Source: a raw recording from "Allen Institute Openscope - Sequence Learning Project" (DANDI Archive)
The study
Head-fixed mice on a running wheel passively watch three 2 s natural movie clips (A, B, C) during multi-plane two-photon imaging of visual cortex. It asks whether cortical neurons come to predict a learned sequence, and whether this is common to several areas.

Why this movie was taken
It is one of many recordings, not chosen for what it shows. Clips and grey screen come in random order; 2 earlier A-B-C training sessions are on record. Awake female mouse 677038, 109 days old, Cux2-CreERT2;Camk2a-tTA;Ai93(TITL-GCaMP6f); primary visual cortex (V1), 173 µm deep, 20 min into the session. GCaMP6f in upper-layer excitatory neurons brightens when a cell fires. Left: fluorescence, fixed contrast. Right: dF/F against each pixel's median in this clip, 0% black to +34% white, so decreases are not shown; flickering speckle is noise. Smoothed; 4 raw frames averaged per frame, about 0.42 s apart, 0 to 59.26 s; 1.21 µm per pixel. Motion-corrected by the authors; no bleaching correction stated. Onsets (s): A -1.3, C 0.7, grey 2.7, A 4.8, C 6.8, B 8.8, 10.8, C 12.8, grey 14.8, C 16.8, 18.8, 20.8, B 22.8, 24.8, grey 26.8, B 28.8, C 30.8, 32.8, grey 34.8, A 36.8, 38.8, C 40.8, A 42.8, grey 44.8, A 46.8, C 48.8, A 50.8, C 52.8, 54.8, B 56.8, grey 58.8. Running speed is 0 cm/s throughout.

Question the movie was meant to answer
Which cells, if any, change in brightness, when, and is there any relation to the clips or grey screen?

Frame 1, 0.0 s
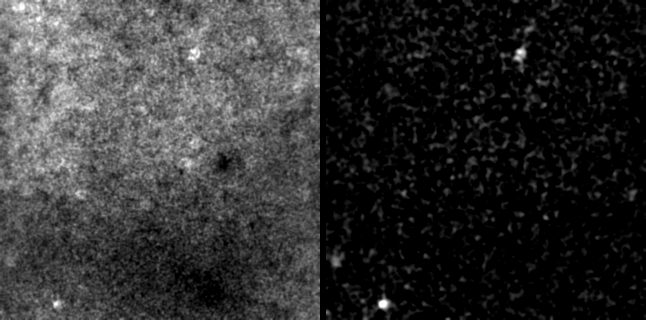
The tissue is layer 2/3 of primary visual cortex in an awake, stationary mouse, where excitatory neurons carry GCaMP6f, a cytosolic sensor that brightens when spikes let calcium into the cell. These neurons receive visual drive through layer 4, along with local, inhibitory and feedback input from other areas, and each usually fires sparsely, for only some image features. One calcium transient rises within tens to hundreds of milliseconds and decays over roughly a second or less, so at 0.42 s per frame bursts are visible but individual spikes are not. The random order of clips and grey tests whether cells follow the content of a clip, its onset, or neither; after A-B-C training, an expectation signal is also conceivable.

Clip A has been on for 1.3 s, and the population is mostly quiet. Two compact, soma-sized sources stand well above their own medians, one in the upper field and a stronger one near the lower left corner, with a fainter one at the nearby edge. The upper cell has a ring-like outline, as expected when the sensor stays out of the nucleus. The dark patches are probably blood vessels or their shadows. These cells may be responding to A or firing spontaneously; a single frame cannot distinguish these, and repeats of A will be the test.

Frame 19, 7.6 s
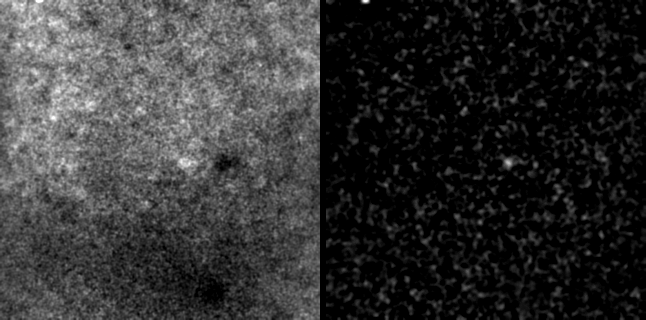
Small, changing sets of layer 2/3 neurons fire in turn, and the second A brings back both cells seen in the first. Early in the first C (1.3 s), the A cells have gone quiet, while two other somata in the upper field and a source cut by the top edge near the upper left corner brighten. That edge source is up again at 7.6 s, about 0.8 s into the next C, but its two companions are not; a cell beside the vessel-like dark patch rises weakly instead. In the second A, a cell cut by the bottom edge flashes 0.2 s after onset. The lower-left cell is then up at 5.9 and 6.3 s (1.1 and 1.5 s into A), and the upper cell at 5.9 s only. Two repeats suggest these neurons may respond to particular moments in a clip, but chance firing remains possible.

Grey also has activity, at the right edge at 3.8 s and in the upper right field at 4.2–4.6 s. The whole field dims by about 6% at 6.3 s, so the lower-left cell's rise there looks smaller than it is. Less neuropil activity, less stray screen light or a small focus change could each cause this.

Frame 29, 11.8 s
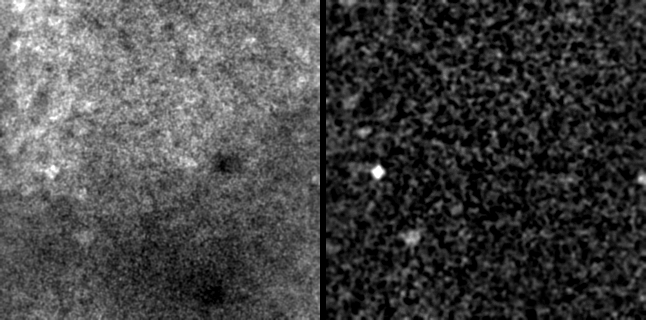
Layer 2/3 activity moves to new cells as C gives way to two successive presentations of B, and one cell now shows a possible link to B. Late in C (8.4 s), a soma near the top edge rises modestly as the 7.6 s sources fade, and at B onset (8.8 s) almost nothing is active, so no onset burst is evident. A cell in the lower-left field rises weakly at 9.7 s, 0.9 s into B, and again more clearly at 11.8 s, 1.0 s into the repeat, consistent with tuning to that part of the clip.

Other cells are less consistent. The strongest soma at 11.8 s was silent at the matching phase of the first B, which suggests variable responsiveness or spontaneous firing. Two upper cells fire at 10.5 s; the right-hand one is still decaying at 10.9 s, as calcium outlasts spiking.

The whole field also lifts at 9.7 and 11.8 s, perhaps from neuropil driven by B, though a focus shift could do this too.

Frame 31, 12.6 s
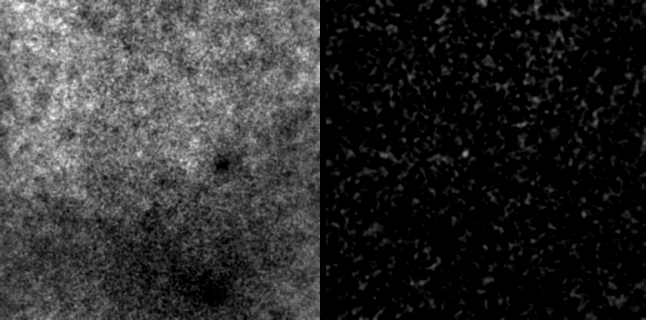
Activity in layer 2/3 passes quickly from one small set of neurons to another late in the repeated B, then no cell stands out clearly. By 12.2 s the strongest soma has fallen to a weak remnant and the candidate B cell has faded, while two new compact sources, probably somata, appear in the upper field. The right-edge source, up since 11.3 s, persists until 12.2 s. Such short events fit brief bursts whose calcium is soon cleared, although the display saturates, so the strong cell's true peak and decay rate are unknown.

At 12.6 s, 1.8 s into B, no bright pair matches the one seen 1.7 s into the first B, which argues against a reliable late-B response. The whole field also falls, from about 5% above its median to 1% below. It fell to the same level 1.7 s into the first B, so the drop may belong to late B. Vessel-like dark areas and quiet tissue dim together, as expected of a diffuse signal such as out-of-focus neuropil or stray screen light; a focus change is also possible. No build-up before C is visible.

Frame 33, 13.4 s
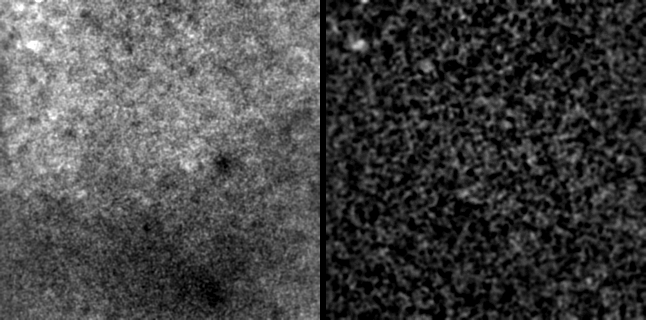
Early in the third C, a small set of layer 2/3 neurons fires, and one member has now been up early in every C. By 13.4 s, 0.6 s into the clip, a soma near the upper left corner brightens clearly, a weaker one rises to its right, and the source cut by the top edge is also up. Only the edge source matches the earlier Cs. The two upper somata of the first C lay elsewhere, the nearer one about 100 µm from the soma now firing in the upper left, so these are different cells. The edge neuron may follow C's content, while the others join on single repeats so far.

At 13.0 s, about 0.2 s after onset, these cells are still quiet and only faint spots elsewhere stand out. That fits drive by an early image feature better than by the onset itself.

The field rises across C onset to about 5% above its median, quiet areas included. Visually driven neuropil could contribute, but stray screen light or a focus change would look the same.

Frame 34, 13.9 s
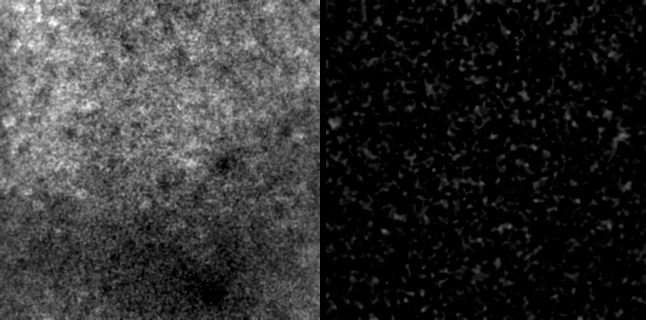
The early-C neurons no longer stand out by 13.9 s, 1.1 s into the clip. The upper-left soma, its weaker neighbour and the top-edge source have all sunk into the background within one 0.42 s step. The upper-left soma falls relative to the tissue around it as well, so brief firing followed by calcium clearance is the likely cause, even though most of the field drops below its median at once.

Dark spots look clearer as the field dims, which is what any loss of diffuse light would do; no sideways shift of more than about half a micrometre accompanies it, although a small axial shift cannot be excluded. The field was also level or lifted early in the two previous Cs and below its median by 1.4–1.6 s, whereas it dimmed earlier in A. The slow signal may therefore follow the clips, through neuropil or stray screen light.

Near the right edge, a faint, branching, elongated structure stands out slightly. It could be an active dendrite, but it barely exceeds the speckle. No new soma clearly fires, and the proposed early-C cells still need later repeats.

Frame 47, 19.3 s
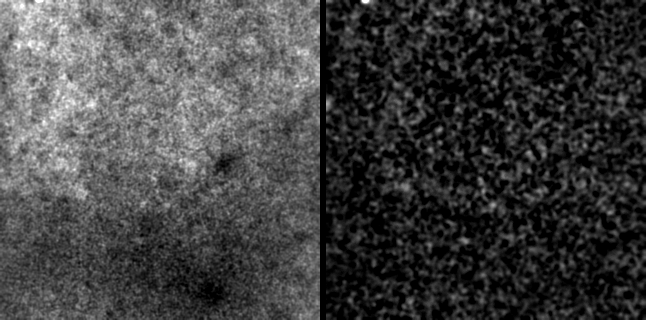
Layer 2/3 firing keeps passing between small sets of cells, while one source now looks more tied to C than its former companions. The source cut by the top edge, near the upper left corner, is up 0.9 s into C (17.7 s) and strongly up 0.5 s into the next (19.3 s). It has now been active early in all five Cs, fitting drive by an early image feature. Neither the first C's upper somata nor the upper-left soma of the third C joins it in these frames, so there is no fixed group.

Late C is only partly reproducible. A soma in the upper right field is up 1.5 s into the third C (14.3 s) and 1.3 s into the fourth (18.1 s), but also late in grey (16.4 s). The left-edge soma that fires at 14.7 s is silent at 18.5 s, when a probable neighbour about one soma width away brightens instead. Grey is not silent either, since a corner soma fires at 15.6 s. Cells lit at 16.8 s, right at C onset, may carry over from grey.

The field lifts at 17.7 and 19.3 s, possibly from C-driven neuropil, though stray screen light or focus shifts remain alternatives.

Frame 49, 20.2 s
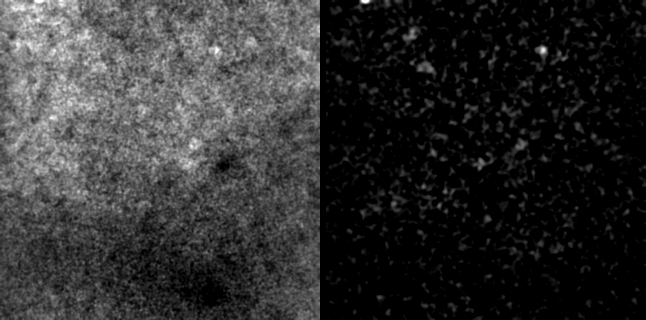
The top-edge neuron keeps its calcium high well into this C, while other layer 2/3 cells join more briefly. Its source is still bright 1.0 s and 1.4 s after onset, whereas it had faded by 1.1 s in the third C. GCaMP6f clears quickly, so continued or stronger firing is likely, although a source cut by the edge could also change with small tissue movement. A neighbouring edge source, about one or two soma widths away, brightens at 19.8 s and is gone by 20.2 s.

At 20.2 s, 1.4 s into C, a soma in the upper right field brightens within one step. It is the one that fired 1.5 and 1.3 s into the two preceding Cs, so it may follow a later image in the clip, although it also fired once late in grey. Two weaker patches in the upper left have no such history.

Most of the field drops below its median from 19.3 to 20.2 s, even though C is still playing, much as it did in the middle to late part of earlier Cs. A diffuse signal that follows C's images, from neuropil or stray screen light, fits this. Two ring-like somata beside the dark vessel-like patch look crisper with little dF/F, as expected when diffuse light falls.

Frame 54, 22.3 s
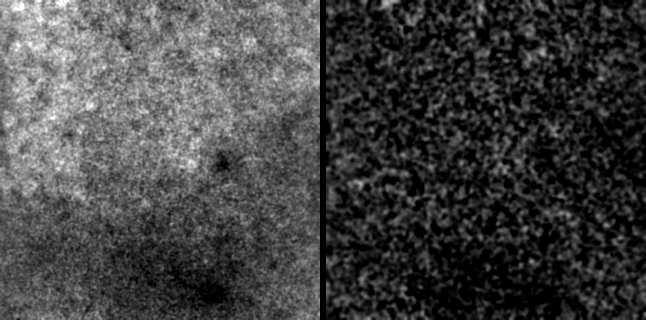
The top-edge neuron completes another cycle, making it the best candidate for a C-driven layer 2/3 cell. It is silent by 20.6 s, late in one C, still down 0.2 s into the next, strongly up at 0.6 s (21.4 s), weaker by 21.9 s and almost gone by 22.3 s. It has been active early in all six Cs, which fits recurring visual drive better than one long event. Its edge neighbour joins at 21.4 s, as it did in the previous C, while the early upper pair is absent again.

Other activity is less repeatable. A soma in the left field saturates the display at 20.6 s, with a faint process-like extension, then leaves only a trace by 21.0 s. A brief burst with fast calcium clearance is likely, since no sideways tissue movement larger than about half a micrometre accompanies the loss, though the lifting field hides part of the remnant. It has no match 1.5 s into the next C, though that is slightly earlier in the clip. A central soma flashes at 21.4 s only, and a weak ring-like cell at 21.9 s.

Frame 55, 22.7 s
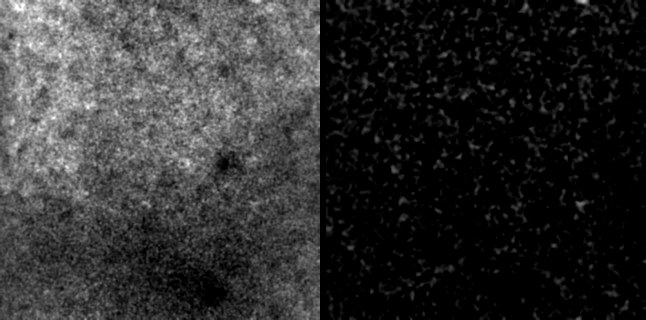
Layer 2/3 reaches the end of this C with little firing. The top-edge neuron linked to early C has now dropped out completely at 22.7 s, 1.9 s into the clip, so its activity was again confined to the early-to-middle part of C. A different source, cut by the top edge in the right half of the field, brightens within one step, and a weaker compact spot appears in the right-hand field beyond the vessel-like patch. Both exceed the speckle while their surroundings fall, so local calcium entry is plausible. Being so late in C, they could follow its final images or fire spontaneously, and a single frame cannot decide.

Most of the field drops below its median at once. It was also below the median late in most earlier Cs, so a diffuse signal that follows the clip, from neuropil or stray screen light, is a better explanation than an unrelated focus shift. Small dark spots and a ring-like soma beside the vessel-like patch look crisper, as expected when diffuse light falls. No widespread build-up before B is visible, but the dimming could hide a weak one.

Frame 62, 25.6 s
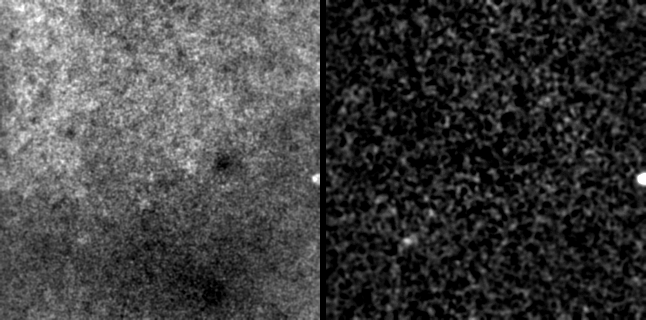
Two layer 2/3 cells now show activity linked to B. A soma in the lower-left field, at the same place as the B candidate seen earlier, brightens 0.7 s into this B (23.5 s) and 0.8 s into its repeat (25.6 s), and does not stand out between. That makes four of four B presentations at 0.7–1.0 s, which fits drive by a particular image feature. A stronger source cut by the right edge is up at 23.5 s, saturated at 24.4 s, about half as bright at 24.8 s and saturated again at 25.6 s. It was also up during the two earlier Bs, though weakly in the first, so it is probably B-driven. The right-edge source seen in grey at 3.8 s lies about 40 µm away and is another cell. The dip between its two peaks falls at the change from one B to the next and fits two bursts with partial calcium clearance.

The field lifts at 23.5 and 25.6 s, close to the phase of the earlier B lifts. This strengthens the case for a B-locked diffuse signal, from neuropil or stray screen light.

The top-edge C neuron does not stand out, supporting its preference for C. Nothing new clearly fires 0.3 s into the first of these Bs, so again there is no onset burst.

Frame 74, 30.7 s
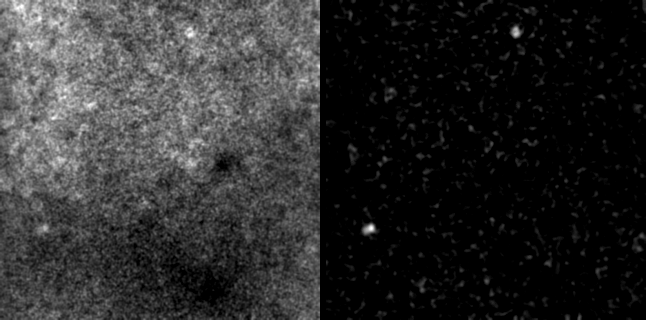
The lower-left B candidate brightens again 1.0 s into the next B (29.8 s), making five of five presentations, although this rise is weak. Its recurrence at a matching phase after grey supports drive by a particular image feature. The right-edge source is up late in the repeated B (26.5 s) and again, more weakly, at 29.8 and 30.3 s, so it too has been active in all five Bs, with very variable strength.

Some late-B firing recurs as well. The saturated upper-left soma at 26.5 s is the one that fired 1.4 s into an earlier B (12.2 s), and a weaker cell above it also fired at 10.5 s, 1.7 s into B; neither stands out at 30.7 s, when an upper soma and another lower-left cell fire instead. Grey has a left-edge soma at 27.3 s and a lower-right one at 28.2 s.

A top-edge source is faint at 27.3 s in grey, strong at 28.6 s, late in grey, and still strong 0.2 s into B (29.0 s). It lies about 80 µm along the edge from the C neuron, so it is a different cell, and the C neuron itself stays quiet. Its firing began before B, so B onset did not trigger it.

The field lifts again at 29.8 s, as in every B, but also modestly in grey at 27.3 s, so B-driven neuropil cannot explain all of it.

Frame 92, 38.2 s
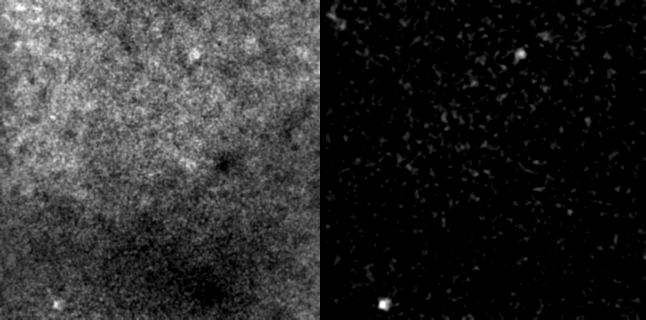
Activity linked to clip A returns in layer 2/3. The soma near the lower-left corner fires strongly at 38.2 s, 1.4 s into A, and has now been active in all three As at 1.1–1.5 s, which fits tuning to a particular image feature. The upper ring-like cell is up at 37.8 and 38.2 s and has likewise fired in every A, in the second already at 1.1 s. The bottom-edge cell flashes 0.2 s into A (37.0 s), as it did in the previous A.

The top-edge C neuron is up 0.7 s into one C (31.5 s), gone by 1.1 s, and up 0.4 s into the next (33.2 s), again early. At 31.5 s the upper-left soma of the third C fires with it, at a matching phase. Another upper-left soma saturates late in both Cs (32.4 and 34.5 s, 1.6–1.7 s), so it too may follow a C image.

A right-edge source saturates 0.9 s into grey (35.7 s). It lies at the place active in grey at 3.8 s, about 40 µm from the B-linked one, and was silent in the two greys between, so a grey link is uncertain. An upper-right soma joins it at 36.1 s. The field lifts in C, grey and 0.2 s into A as well as in B, but then dims at 38.2 s, as it did in the last A.

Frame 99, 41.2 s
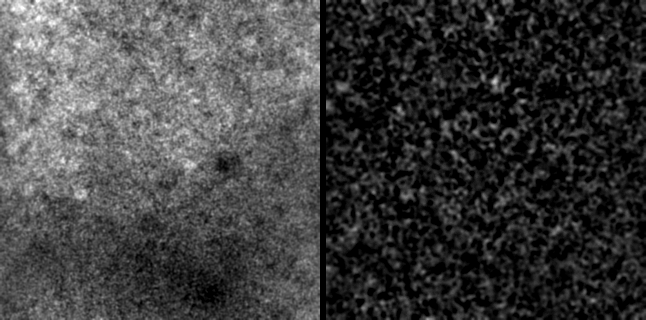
The repeat of A drives the same two layer 2/3 cells again, the clearest match to clip content so far. At 39.9 and 40.3 s, 1.1 and 1.5 s into A, the lower-left corner soma and the upper soma both fire strongly, as they did in the previous A. Each is now four for four, at 1.0–1.5 s, which fits tuning to a shared or nearby moment in the clip. The field is dim at 40.3 s, but it is nearly as dim at 39.5 s with both cells silent, so a change in the whole field cannot explain them.

The tuning is not strictly one-phase: the corner source is also weakly up at 39.1 s, 0.3 s into A. A separate source cut at the lower-left corner of the field is up at 39.5 s, 0.7 s into A, as it was 0.7 s into the second A. Both main cells have nearly faded by C onset, consistent with rapid calcium clearance.

A left-field soma flashes late in the first of these As (38.7 s, 1.9 s). It matches one that fired at 0.4–0.8 s, late in the first A and into C, but it stayed silent late in the second, so any link to late A is weak. The top-edge C candidate is at most faint 0.4 s into this C.

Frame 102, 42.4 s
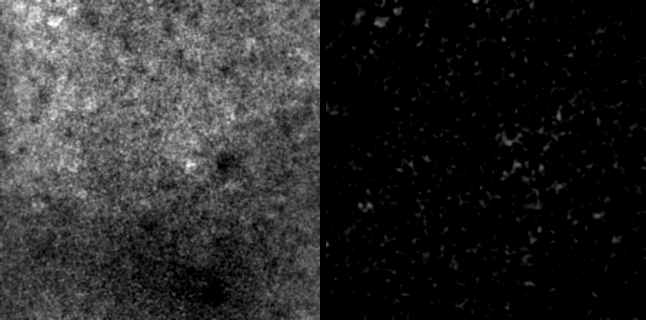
The top-edge candidate fires again in this C, only slightly later than its near-absence at 0.4 s suggested. The source cut by the edge near the upper left corner is bright at 41.6 s, 0.8 s into the clip, and gone by 42.0 s. This supports drive by an early image feature in C, with timing or strength that varies between repeats.

As it falls, a compact source just inside the top edge rises at 42.0 s, followed by a weaker group in the upper left at 42.4 s. These are separate from it by about 40 µm or more along the edge or into the field, so they are probably other cells following successive images. A lower-central, probable soma appears only at 41.6 s, consistent with a brief burst.

The field then drops below its median, as it has from the middle of most Cs, so a diffuse signal following the clip is more likely than an unrelated focus change. The resting image and a source beside the vessel-like patch gain contrast with little dF/F, as expected when diffuse light falls. No widespread build-up before A is visible, though the dimming could hide a weak one.

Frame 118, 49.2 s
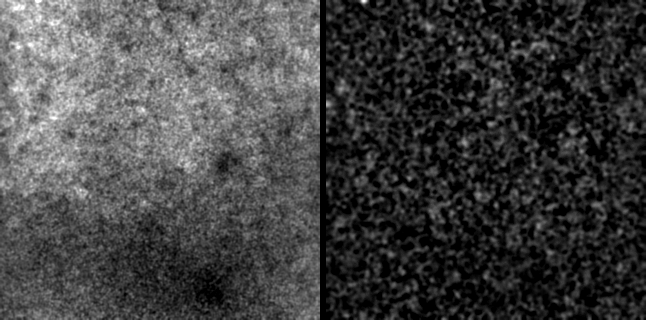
Layer 2/3 again shows activity linked to A and C. In the first of these As the source near the lower-left corner fires strongly at 44.1 s, 1.3 s into the clip, while the upper cell is at most weak; in the second the corner source is up at 47.9 s, 1.1 s in, and the upper ring-like patch again rises only weakly. The corner cell has thus fired in all six As, and the upper cell responds with varying strength. The source cut at the lower-left corner of the field is also up in the first, at 43.3–44.1 s.

A bottom-edge cell, several soma widths from the corner source, saturates 0.3 s into A (47.1 s) and is gone by 47.9 s. It flashed 0.2 s into two earlier As, so it may follow A's first images. Grey is not quiet: sources near the left edge and left of centre are bright at 46.2–46.7 s.

The top-edge C candidate is up 0.4 s into C (49.2 s), so it has appeared early in all ten Cs.

The field is dim through most of both As, as in earlier As, then lifts in grey and early in C. This slow signal therefore does follow the clips, as neuropil or stray screen light would.

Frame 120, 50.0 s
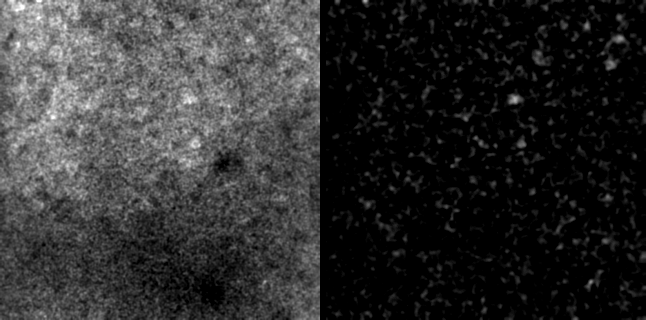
The top-edge neuron near the upper left corner completes another early-C response, and its timing fits a brief burst to an early image feature. Its source grows from modest at 0.4 s into the clip to saturated at 0.8 s (49.6 s), then drops to a weak remnant by 1.2 s. It rises while most of the field falls, so a field-wide brightness change cannot explain it, and no clear sideways movement accompanies it.

By 50.0 s several compact sources, probably somata, stand out weakly: one in the upper central field, one beside the vessel-like patch and a pair near the upper right edge. One of that pair also rose 1.2 s into an earlier C (8.0 s), so firing to a later image in C is possible, whereas the upper central one matches a source seen in grey at 3.4 s. Ring-like somata look crisper as the field dims further, as expected when diffuse light falls. No widespread build-up before A is visible.

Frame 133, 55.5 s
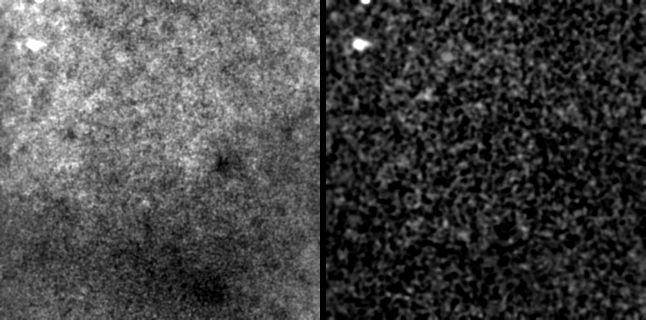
The neuron cut by the top edge near the upper left corner fires strongly early in C again, saturating 0.7 s into the second of two successive Cs (55.5 s). In the first it is at most weak, at 0.6 and 1.0 s. A soma just below it saturates at 55.5 s too. This is the upper-left cell active 0.6–0.7 s into two earlier Cs (13.4 and 31.5 s); it shares C's timing but joins only on some repeats. Both far exceed the lift of the field, so a field-wide brightness change alone is unlikely to explain them.

Other layer 2/3 firing is sparse. A right-field source is up 0.1 s into A (50.9 s), too soon to assign confidently to A, and a ring-like left-field soma 0.2 s into C (53.0 s). In this A the corner cell rises only weakly at 1.3 s (52.1 s), its seventh A of seven, and the upper cell does not rise at all, so response strength varies between repeats while timing holds.

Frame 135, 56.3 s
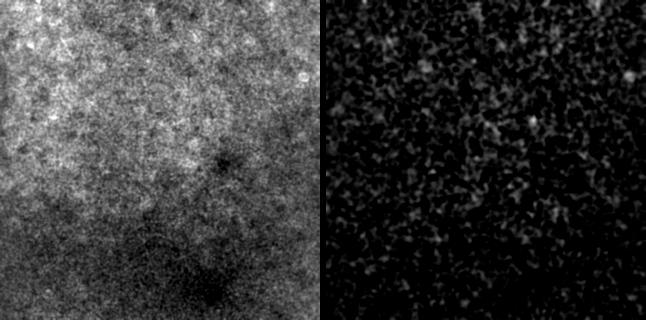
Early-C firing in layer 2/3 ends quickly, and the two active neurons do not fall in step. By 55.9 s, 1.1 s into the clip, the upper-left soma has dropped from saturation to a faint remnant, while the top-edge neuron is still bright; by 56.3 s only a trace of that source is left. The soma probably fired one short burst, and the edge neuron perhaps fired slightly longer or more strongly, as it did in an earlier C, although saturation hides both peaks.

At 56.3 s, 1.5 s into C, a ring-like soma near the right edge, a compact source in the right-hand field and a broader upper patch rise weakly. Weak sources near the upper right also appeared 1.2–1.4 s into two earlier Cs. The right-edge soma itself was weakly up 1.5 s into the third C, but fired more strongly late in a B (10.5 s), so a later image in C may drive it without being its only cause. The field dims at this phase of most Cs too, yet these cells rise relative to the tissue around them. No widespread build-up before B is visible.

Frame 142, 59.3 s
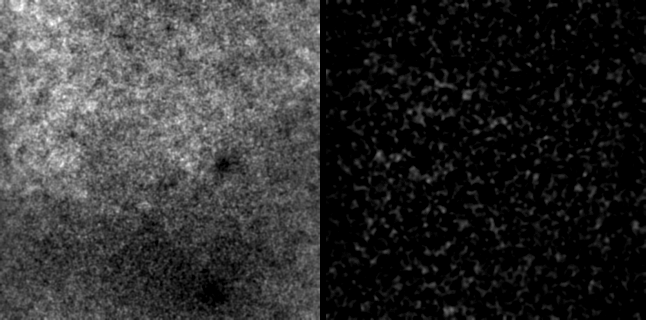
Layer 2/3 firing passes through several cells during this last B, then subsides in grey. The lower-left B cell brightens again 0.8 s into the clip (57.6 s), making six of six Bs at 0.7–1.0 s, and leaves only a faint spot by 1.2 s. The right-edge source is weakly up from 1.2 to 1.6 s, so it has joined every B too, with variable strength. The top-edge C neuron does not stand out.

Other cells flash singly. An upper-field soma brightens 1.9 s into C (56.7 s), apparently separate from the weak patch seen just before, and is gone 0.4 s into B. An upper-left soma saturates at 58.0 s and is gone by 58.4 s, when a left-edge cell rises; a central soma follows at 58.8 s, too close to the switch to assign to grey. Each lasts about one frame, which fits brief bursts followed by fast calcium clearance.

At 0.5 s into grey, no cell fires clearly. The clip ends with cells that recur at fixed moments of A, B and C, and no clear sign of prediction.

